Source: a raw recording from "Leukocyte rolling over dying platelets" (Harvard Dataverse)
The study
Leukocytes are perfused through flow chambers over surface-bound platelets at different shear rates, to assess binding kinetics and interaction strength on dying relative to healthy platelet monolayers. The archive does not say which recordings have which platelets.

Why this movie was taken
It is recording 7 of 8 made in sequence in one 300 µm wide channel with shear stepped up (100, 100, 300, 300, 300, 600, 1800, 1800 per second), starting 31 min after the first. Shear here is 1800 per second (file name). 'Spread' in the name is inferred to mean spread, probably healthy, platelets. Notes list 100 µg/ml fibrinogen, presumably the coating. Species, leukocyte subtype, dye and platelet treatment are unknown. Single panel, grey: TRITC fluorescence of labelled cells, inferred from size to be leukocytes; platelets are not visible. 40x objective, 0.425 µm per pixel, field 218 x 166 µm. 301 frames, 0 to 299.4 s, 1 s apart (first interval 0.4 s). Exposure 80 ms, so fast cells may streak, and a cell may travel more than its diameter between frames, making identity hard to follow. Flow is inferred to run bottom to top; its onset time is unknown. Frames are downscaled, with one fixed contrast (gamma 0.75).

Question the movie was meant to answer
How do leukocytes interact with the platelet-bearing surface at this shear rate, and does this change during the recording?

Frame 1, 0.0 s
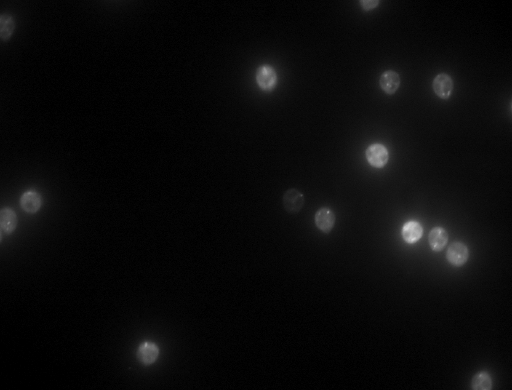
Leukocytes are being tested for how firmly they can hold a platelet-covered wall against strong flow. In other work, platelet P-selectin first tethers leukocytes and lets them roll, probably through PSGL-1; the activated leukocyte integrin Mac-1 can then arrest cells by binding platelet GPIbα or fibrinogen [PMC5477519]. Which of these operate here is unknown, since neither the receptors nor the platelets are visible, and the platelets are only inferred to be spread and healthy. The shear step asks whether adhesion survives a higher load: in a water-like buffer, 1800 per second would give roughly 1.8 Pa of wall stress.

About 16 labelled cells, some cut by the field edge, are present, each roughly 10–11 µm across. All are sharp. A free cell near the wall at this shear would cover hundreds of micrometres during the exposure, so these cells are held or strongly slowed by the surface, or flow has not yet started. Rolling cells would look as sharp as arrested ones, because at 10 µm/s a cell moves under 1 µm in 80 ms. One frame cannot separate the two. Only the cell cut by the downstream edge is probably carried over, since a cell occupies the same spot in the preceding 300 and 600 per second recordings of this field. Several cells are slightly elongated along the inferred flow axis, which would fit drag against an anchored contact.

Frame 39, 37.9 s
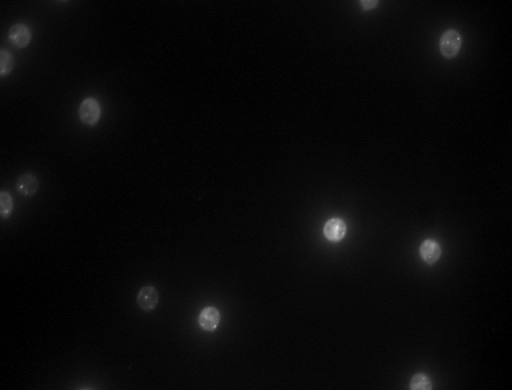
Under this load the leukocytes roll along the wall, so flow is on. Almost every cell from the first frame has been replaced, so most are passing through. Three neighbours move together downstream, matching the inferred flow, at about 6–9 µm/s, while others average 12–15; over all cells, one-second speeds centre near 9 µm/s and mostly span 5–18. A free cell at their height would go roughly a thousandfold faster, so bonds must form at each cell's leading side as those at its rear break. In the preceding recordings of this channel, cells roll at about 1.5 µm/s at 300 per second and 4 at 600, so the higher load speeds rolling without abolishing it. P-selectin–PSGL-1 would fit, and in neutrophils on P-selectin load-bearing membrane tethers stabilise rolling at high shear [PMC4928115], but neither is visible here.

Only the cell cut by the downstream edge stays put throughout, probably arrested, perhaps by integrin; it already held this spot through the preceding 600 per second recording and the last one at 300. The number of cells falls to about seven near 13 s, exceeds 20 near 25 s, then drops to about a dozen, probably reflecting uneven arrival of rollers from upstream rather than changing adhesion. No capture from the free stream is seen.

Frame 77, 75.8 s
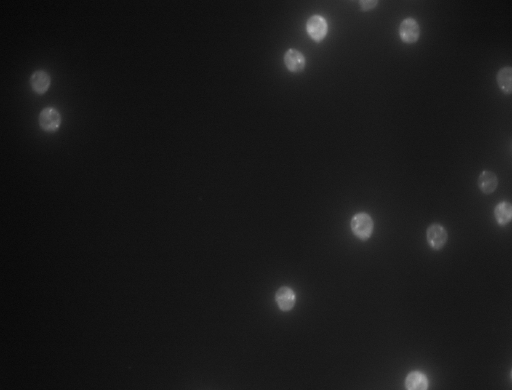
The leukocytes keep rolling, with no sign that the wall is arresting more of them. Easily followed cells advance downstream at about 7–10 µm/s, but many others average 12–18; over all cells, one-second speeds centre near 10–11 µm/s and mostly span 5–21. Cells therefore differ widely in how well the wall brakes them, and rolling is on average slightly faster than in the first 38 s. Two upstream neighbours hold nearly the same spacing while covering about 60 µm in 6 s. An exceptionally bright cell rolls at about 8.5 µm/s between 57 and 63 s, so its heavier label, perhaps from damage or dye loading, does not mark weaker adhesion. The puncta in one dim cell shift position as it travels, which fits true rolling rather than sliding.

Cell number climbs to above 25 near 63 s, then returns to about 13, again probably a clustered arrival. Only the cell at the downstream edge has stayed arrested, so bonds here mostly turn over rather than lock.

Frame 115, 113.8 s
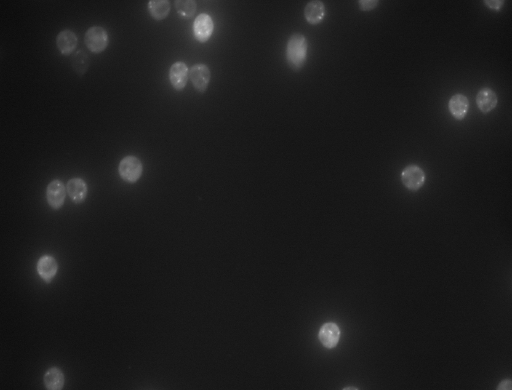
Rolling continues, and where a leukocyte is on the wall now visibly shapes how well it is braked. In the places where earlier cells had crept, the new arrivals again move at about 7 µm/s, and where earlier cells had run they reach about 13; a fixed patchwork of platelet ligand would explain this better than differences between cells alone. One faintly labelled cell averages about 6 µm/s between 100.8 and 113.8 s, but it slows from about 14 to 3 along the way, so a single cell can change grip severalfold. A group near one side probably reaches 11–14 µm/s between 94.8 and 100.8 s. Several rollers taper upstream, strengthening the case for drag against a trailing anchor, perhaps a stretched contact or membrane tether.

A dense group has entered by 81.8 s and spreads along the flow, so its members probably roll independently rather than as a firm aggregate. Leukocytes can capture one another through L-selectin–PSGL-1 in other work [PMC5437312], but no such capture is seen. Cell number stays mostly near 20–25 after 81.8 s, again likely supply.

The blurred, elongated cell at 113.8 s may be skipping forward between bonds or sitting above focus. The downstream-edge cell remains the only one clearly arrested.

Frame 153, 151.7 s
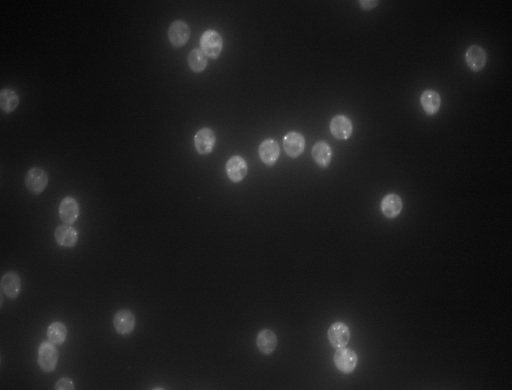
The wall still slows leukocytes by rolling rather than stopping them, and place governs much of the braking: cells move at about 9 µm/s where earlier ones had been slowest and 18 where they had been fastest. Individual cells fit this range. One punctate cell rolls about 6 µm/s between 126.7 and 132.7 s, while others probably reach 12–16, and two very dim cells travel at about 10–11 µm/s. Rolling is on average somewhat faster than in the preceding interval, by roughly a fifth after allowing for place, which could reflect fewer bonds per cell or a small rise in flow.

An intensely bright cell rolls in at the upstream edge near 128 s and crosses the whole field by about 137 s at roughly 19 µm/s, slowing near the exit. A fainter neighbour keeps pace beside it for the whole crossing, the two exchanging the lead. Both run through a strip where earlier cells had also been fast, so local ligand explains the speed better than damage to the bright cell, which in any case did not land from the stream here.

Cell number swings between about 19 and 29, again probably supply. Touching cells at 145.7 and 151.7 s may be crowded rollers; mutual capture is not shown. No new arrest is evident, and the downstream-edge cell still holds.

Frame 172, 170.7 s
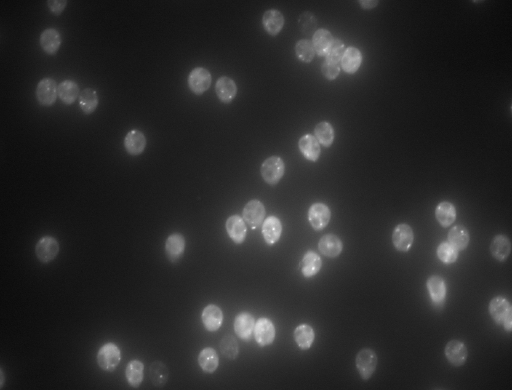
A large wave of leukocytes now rolls through: visible cells rise from about 26 to more than 45. More cells reaching this stretch from upstream best explains the rise, because the wall still brakes rather than stops them. The downstream-edge cell remains the only clear arrest.

Crowding has not made the rollers move as one. A very dim cell starts nearly 30 µm upstream of a bright neighbour at 161.7 s and ends about 15 µm ahead of it at 170.7 s, averaging roughly 14 µm/s against 9 µm/s. A loose group near one side advances only about 5–6 µm/s, its spacing changing as it goes, over a part of the wall where earlier cells also rolled slowly. Local platelet density would explain this best; different bond numbers may add to it, and neighbours might also shield one another from flow.

Because this dim, intact-looking cell is so fast, damage is not needed to explain fast rolling. Touching and overlapping cells make mutual capture possible, but overtaking and regrouping argue against firm aggregates, and no such capture is seen.

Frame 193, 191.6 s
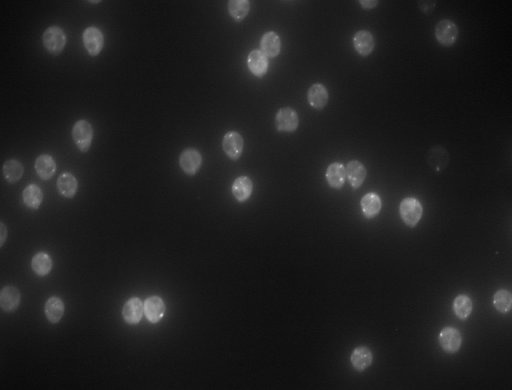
Individual leukocytes roll unevenly, and most of the spread in speed is change within a cell rather than fixed differences between cells. An exceptionally bright cell moves about 5.5 µm/s between 177.6 and 181.6 s, then 12–13 µm/s over the next 3 s. A very dim, punctate cell averages about 12 µm/s from 170.7 to 181.6 s, ranging from about 6 to 17 from second to second. Part of this follows the wall: cells move at about 6 µm/s where earlier cells had been slowest and 13 where they had been fastest, as patchy platelet ligand would produce. The remainder, including the bright cell's change over unremarkable wall, probably reflects chance gains and losses of a few bonds. Another dim cell reaches about 20 µm/s near the end.

At 173.7 s one cell's internal texture is drawn into streaks along the flow, which favours a brief forward slip during the exposure over defocus.

A dense central cluster at 184.6 s has dispersed by 187.6 s, arguing again against firm leukocyte–leukocyte bonding. Numbers ease from over 45 to about 35–40, with a gap upstream, probably reflecting supply. The downstream-edge cell still holds; no other arrest is evident.

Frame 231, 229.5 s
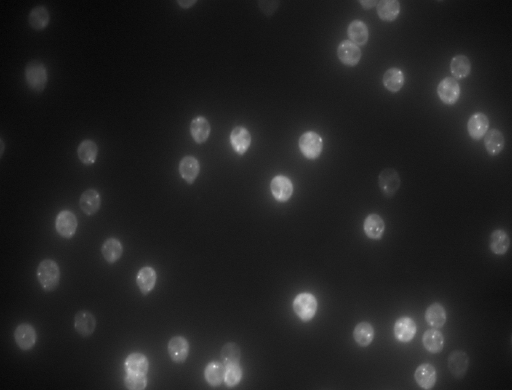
The leukocytes keep rolling, and the wall brakes them slightly less than in the wave before: one-second speeds centre near 11 µm/s, against about 9 in the preceding 40 s. Several distinctive cells travel at about 13–15 µm/s. An unusually bright cell and its neighbour cover about 97 and 108 µm between 216.6 and 223.6 s with the same slight sideways drift, and three faint cells average about 13–14 µm/s after 210.6 s. Fewer simultaneous bonds or a small rise in flow could explain this.

It is not a new or progressive weakening. Cells rolled as fast between 38 and 76 s and again between 115 and 152 s, and some remain slow, one very dim cell making only about 9 µm/s between 204.6 and 210.6 s. Position on the wall matters more: cells move at about 8 µm/s where earlier ones had been slowest and 17 where they had been fastest, so the pattern of strong and weak patches has not been lost or masked.

Numbers stay near 30–35, then exceed 40, again probably supply. A touching trio at 216.6 s is no longer recognisable at 223.6 s, so stable aggregation remains unsupported. The arrested downstream-edge cell still holds, and no other arrest is evident.

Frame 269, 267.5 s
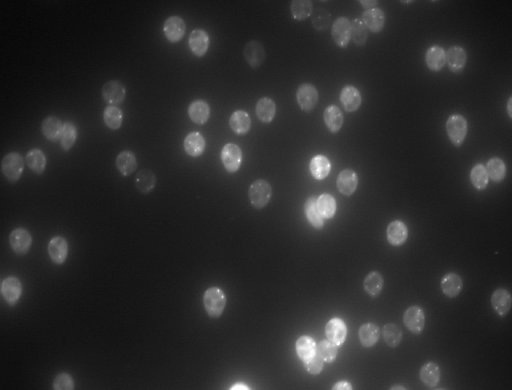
The wall brakes leukocytes about as well as early on, so the slightly faster rolling of the preceding interval has passed: one-second speeds again centre near 9 µm/s. The brightest cell advances roughly 8.5 µm/s between 242.5 and 248.5 s, and another bright one is similar from 235.5 to 242.5 s. In the last 6 s, three faint cells average about 6.5, 9.5 and 10.5 µm/s, while a few others may reach 13–16. Much of this spread repeats from place to place, with cells at about 7 µm/s where earlier ones had been slowest and 15 where they had been fastest. Stable strong and weak patches of ligand, plus fluctuating bond number, therefore explain it better than progressive loss of platelet ligand.

Leukocytes dip to about 30 near 242–248 s, then exceed 50, again probably supply, since the rollers keep moving and only the downstream-edge cell remains clearly arrested. Slow rolling occurs in both sparse and crowded periods, so crowding is not needed for braking.

A touching quartet at 248.5 s appears to loosen by 254.5 s, again arguing against firm aggregates. At 267.5 s a blurred bright cell overlaps a sharp one; it may be lifted above its neighbour or slipping forward, and capture by that neighbour remains only possible.

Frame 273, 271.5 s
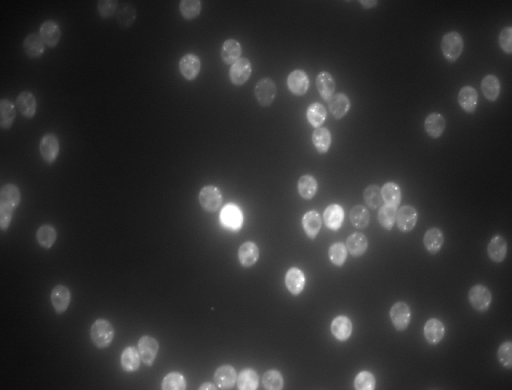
The wall's grip on a single leukocyte changes from second to second. The most intensely labelled cell advances about 15, 7, 23 and then 30 µm/s, while a punctate cell just ahead of it averages about 11 µm/s. Earlier cells crossed the stretch of the largest lurch at an ordinary pace, so a few bonds failing by chance is the likelier cause there than a gap in ligand; damage to this cell is possible. It rolls beside a neighbour for about 2 s, then leaves it behind, so their contact did not bind them firmly.

The blurred, overlapping cell at 267.5 s is sharp a second later and moves ahead at about 14–17 µm/s, while the cell it overlapped makes about 7. This argues against capture by that neighbour and favours a brief slip or lift. Two more blurred cells at 270.5 s probably re-engage some 40 µm downstream by 271.5 s, if matched correctly; landing from the stream is the alternative. They cross a patch where cells have run unusually fast, about 16–25 µm/s, since early in the recording, so weak local ligand would account for the slip.

The upstream quartet also spreads apart. Numbers stay near 50 or slightly above, and the downstream-edge cell still holds.

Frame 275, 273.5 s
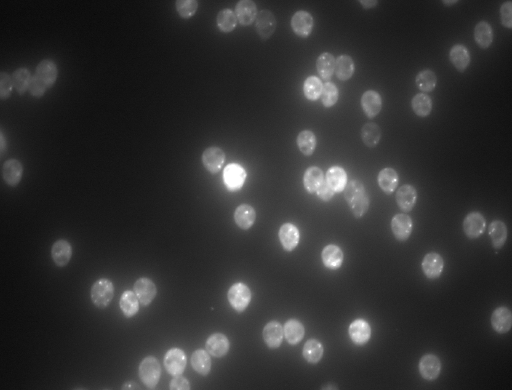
The wall regains its grip on the most intensely labelled leukocyte: after lurching at up to 30 µm/s, it slows to about 10 and then 7 µm/s. It has therefore probably rebuilt several short-lived bonds, and any damage has not abolished its adhesion. Another bright cell upstream slows from about 21 to 9 µm/s, while one nearer the upstream edge speeds up from about 7 to 14. Opposite changes within the same seconds favour local bond turnover or ligand patchiness over a fluctuation in flow.

Differential braking also rearranges groups. In the touching quartet, two punctate cells probably creep at only 3–6 µm/s while a smooth, tapered companion may leap nearly 40 µm. Just beside them, a cell travelling at 13–15 µm/s catches two slower ones, and two dim cells come to overlap. This brings new contacts, but capture is not shown. Numbers remain in the upper 50s, and the downstream-edge cell still holds.

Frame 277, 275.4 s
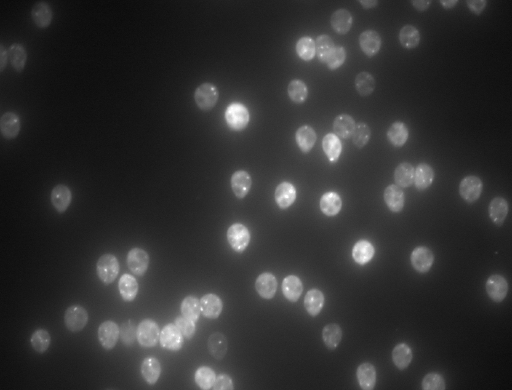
The leukocytes keep exchanging wall bonds independently, each cell's braking rising and falling by the second. The most intensely labelled cell, which had regained its grip, loosens again, from about 10 to 16 µm/s, while a bright cell upstream of it slows from about 17 to 8 and the cell ahead stays near 12–14. These opposite changes again favour local bond turnover over a change in flow.

A touching pair separates because one member slows from about 12 to 6 µm/s while the other stays near 10–11, so that contact was not firm. By contrast, three neighbours further upstream have kept creeping at about 3–7 µm/s for several seconds; this could mean a ligand-rich platelet patch, more bonds per cell, or mutual shielding from flow.

One bright cell rolling at about 7 µm/s is now drawn to a point upstream with a bright spot at its tip, as expected if a trailing contact carries the load. Numbers stay in the upper 50s; only the downstream-edge cell is arrested.

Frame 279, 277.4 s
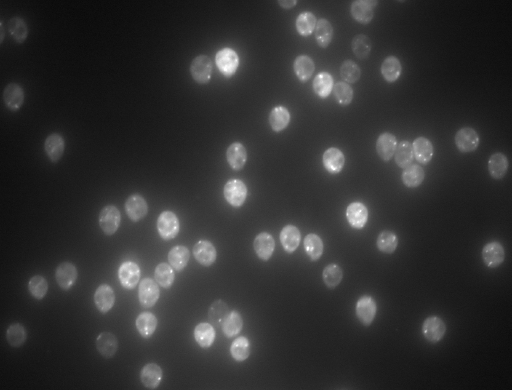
Neighbouring leukocytes tighten and loosen their hold in the same second, so bond turnover under each cell still outweighs any shared change in flow. The most intensely labelled cell slows from about 15 to 8 µm/s after catching a dim neighbour, and three cells rolling nearly abreast converge on about 7.5 µm/s from 9–16. Meanwhile, several others speed up, for example from about 5 to 14 µm/s.

The bright cell with the pointed upstream tip probably creeps at 6 µm/s, then leaps about 20 µm in the next second and becomes rounder. Sudden release of a load-bearing trailing contact would explain both changes. In a touching trio, one member jumps to about 15 µm/s while two stay near 4–5, arguing against firm cohesion.

A roller slows from about 10 to 3 µm/s as it overlaps the arrested downstream-edge cell, now partly hidden. Obstruction, capture or chance braking could each explain this, and the encounter is too brief to decide. Numbers stay in the 50s.

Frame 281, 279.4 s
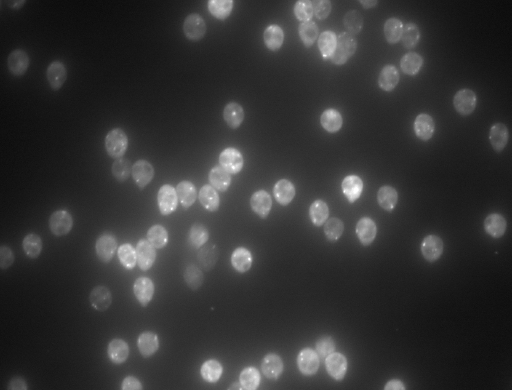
The wall briefly loses its hold on several crowded leukocytes while their neighbours keep rolling slowly, so release is local. In the upstream cluster of four, one member probably leaps about 30 µm, blurs, then leaps as far again and is sharp beside a bright roller. Brief lift or slip followed by re-engagement fits. A bright companion then probably jumps about 30 µm and blurs, as does the dim cell next to it. The blurred cells lie over a patch of wall where earlier cells had also run at about 17 µm/s, nearly twice the usual pace, so sparse local ligand explains the joint release better than crowding; touching cells elsewhere roll no faster than lone ones. A third blurred cell has no clear predecessor, so landing from the stream is possible.

The downstream quartet also scatters: one creeps at 4–6 µm/s while the others probably leap 20–50 µm. Meanwhile three cells rolling abreast stay near 8 µm/s, and a bright cell holding about 6 µm/s becomes drawn out upstream, consistent with a loaded trailing contact.

The roller overlapping the arrested downstream-edge cell shifts sideways and leaves, favouring brief obstruction over capture. That arrested cell still holds.

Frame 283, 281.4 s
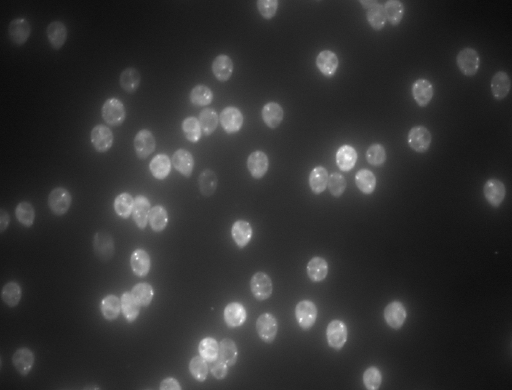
The leukocytes keep loading and releasing their wall contacts, and shape now follows speed in two cells. One rolling at about 6 µm/s is drawn to an upstream point, then rounds up as it moves about 14 µm in the next second. Another slows from about 6 to 5 µm/s and becomes tapered. Both support a trailing contact that carries drag, then lets go.

Release remains recoverable: one cell probably leaps nearly 40 µm, then rolls at about 7. Of the three blurred cells, the dimmest is sharp again a second later, the brightest probably re-engages some 37 µm downstream, and the third cannot be traced. Another faint cell blurs as it speeds from about 8 to 14 µm/s.

Uneven braking also makes clusters. A cell at about 23 µm/s catches a pair, and others gather around a bright roller slowed to about 3. In an older trio the leader falls to the rear, so contact need not mean cohesion. The downstream-edge cell still holds.

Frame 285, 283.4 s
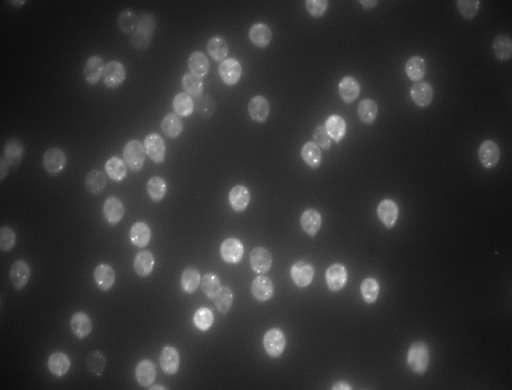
The leukocytes regain wall contacts soon after losing them, so even a slip of tens of micrometres is often recoverable. A bright cell probably leaps about 33 µm, then slows to about 11 µm/s and is drawn to an upstream point, as expected when a new trailing contact takes up load. Another blurs while moving about 20 µm, then is sharp again a similar distance on.

The tapered central roller holds its point at about 7 µm/s and rounds as it reaches 9. A neighbour, however, sharpens upstream while speeding from about 9 to 11, so the link I drew between shape and speed is loose; rotation or the age of the contact may also matter.

Slow cells creeping at 3–8 µm/s line up into a chain as faster ones leave, and one cell in an upstream cluster probably jumps 26 µm from its companions. Two rollers crowding the arrested downstream-edge cell pass on while it holds, again arguing against its capturing them.

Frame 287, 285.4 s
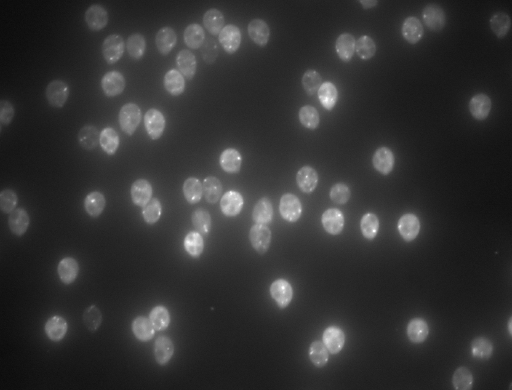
The leukocytes keep slipping and regaining the wall one by one, and a cell that re-engages is not necessarily held securely. The bright, blurred cell near the upstream edge covers about 19 µm and comes back sharp, then probably leaps another 37 µm and is sharp again. It crosses the patch where most cells have run at 20–25 µm/s since early in the recording, so sparse local ligand would let its few bonds fail and reform within a second. One of two touching cells near the downstream edge blurs at about 18 µm/s, shifts sideways and passes its steadier neighbour, so their contact did not bind them.

In the chain, several members creep at about 3–7 µm/s while an adjacent one probably reaches 15–20. Uneven ligand or bond number fits this better than a shared flow change.

The large upstream roller develops a blunt upstream point while still moving at 10–11 µm/s, whereas another keeps its point as it slows from about 9 to 5. Taper therefore probably reports a loaded trailing contact, not slow rolling itself. Numbers remain in the mid-50s, and the downstream-edge cell still holds.

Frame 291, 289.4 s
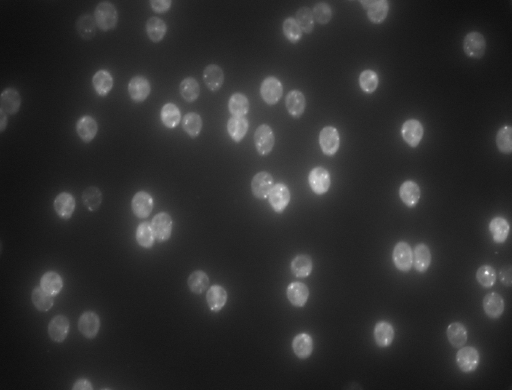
The leukocytes keep breaking and rebuilding their wall bonds, and one shows the cycle clearly. The large roller with the blunt upstream point rounds up while covering about 15 µm in the first second, slows to 8–9 µm/s, and is pointed again at the end. Release of a loaded trailing contact, then formation of a new one, would explain this. A smooth bright cell near it is tapered at 287.4 s, then probably speeds up to 14 and 18 µm/s, which also fits failure of a trailing contact.

Contact may briefly couple cells: a touching bright–dim pair probably moves at about 20 µm/s together, then slows together to about 5. Shared ligand patches could do the same, and the bright cell soon passes its partner, so any link was weak. The trailing member of an upstream trio likewise moves to the lead before ending beside its companions.

Numbers stay in the mid-50s. The arrested downstream-edge cell appears to hold, now partly hidden by a roller; no new arrest is evident.

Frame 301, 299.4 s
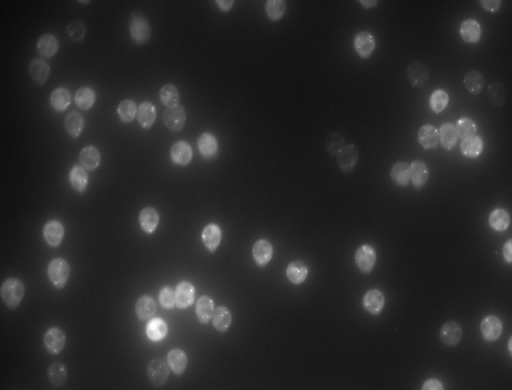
The leukocytes end the recording as they began, rolling on short-lived wall bonds rather than arresting. One very dim cell, followed for nearly the whole interval, averages about 10 µm/s but varies between roughly 4 and 17. A second dim cell enters at about 12 µm/s, probably leaps some 35 µm in the next second where the wall has generally braked cells poorly, then slows through 21 and 15 to 11 as it catches the first. A large bright cell with internally streaked texture moves about 27 µm in one second, then probably slows to 11–12 µm/s. A tapered cell probably rounds as it accelerates from about 9 to 20 µm/s, again fitting release of a trailing contact.

A touching trio, by contrast, probably stays together for 5 s at about 6–7.5 µm/s. Its rear member draws level late, so shared ligand or flow shielding remains as plausible as weak cohesion.

Numbers stay in the upper 50s. Only the downstream-edge cell is clearly arrested, and no sustained weakening of rolling is established: cells still slow and speed up in the same places as before.

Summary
Leukocytes roll over the platelet-bearing surface when short-lived wall bonds form and break fast enough to slow cells without stopping them. P-selectin–PSGL-1 bonds would fit, as in other systems [PMC5477519], but no molecule is visible here. Rolling is under way from the first second, and by 37.9 s rollers have replaced nearly all the first 16 cells. One-second speeds centre near 9–11 µm/s and mostly span 5–20 throughout; this spread does not grow. Most of it is change within each cell, and much of that follows fixed patches of wall where successive cells slow to 6–7 µm/s or run at 15–25. Slightly faster spells (38–76, 115–152 and 191–230 s) pass without a trend. Visible cells exceed 45 at 170.7 s, ease, then reach the upper 50s from about 273 s, because more rollers arrive. In the closely sampled last 30 s, cells lurch, slip tens of micrometres and usually slow again. Touching groups mostly loosen. One cell at the downstream edge stays arrested throughout.

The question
The movie answers largely. At 1800 per second the dominant interaction is unsteady rolling, faster than at 600 (about 4 µm/s) or 300 per second (about 1.5 µm/s) in the same channel, with very little firm arrest. The single arrested cell already held its spot in the preceding 600 and last 300 per second recordings, so it survived the shear steps rather than arresting here. No other held cell is seen; bright objects at the side edge are passing rollers. Cell number rises about 3.5-fold, but no lasting change in braking or arrest is established. One-second sampling leaves some fast cells unmatched, and no unambiguous capture from the stream was seen. Bond kinetics, receptors and the effect of platelet health cannot be judged.

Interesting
1. Rolling flux rises about 3.5-fold: cells crossing mid-field go from about 33 to 116 per 30 s, without general slowing. More cells in suspension, or better capture upstream, could explain it. I am confident in the rise, not its cause. Test by counting free and rolling cells from the inlet onward at constant cell input.

2. The wall has fixed strong and weak patches roughly 10–30 µm across. Slow and fast places match between the first and second halves, and partly match the 600 per second recording of this field. Patchy platelet ligand is likely; surface relief or local flow could contribute. Confidence in the pattern is high. Many of the long slips (270.5, 279.4, 285.4 s) fall on weak patches. Test by mapping speeds onto labelled platelets and P-selectin.

3. Some rollers taper upstream, then round up as they jump (277.4, 281.4, 299.4 s). This could report failure of a load-bearing trailing contact or tether, as seen in neutrophils on P-selectin [PMC4928115]. Across isolated cells, taper is only slightly commoner in slow steps, so confidence is moderate. Test with membrane dye and fast footprint imaging, with and without P-selectin or PSGL-1 blockade.

4. Neighbours change speed in opposite directions within the same second (273.5–277.4 s), and the average speed fluctuates no more than independent cells would, so shared flow changes are not the cause. Touching cells roll slightly slower, not faster, so crowding does not loosen them; shielding or weak cohesion may contribute. Test at low and high cell density.

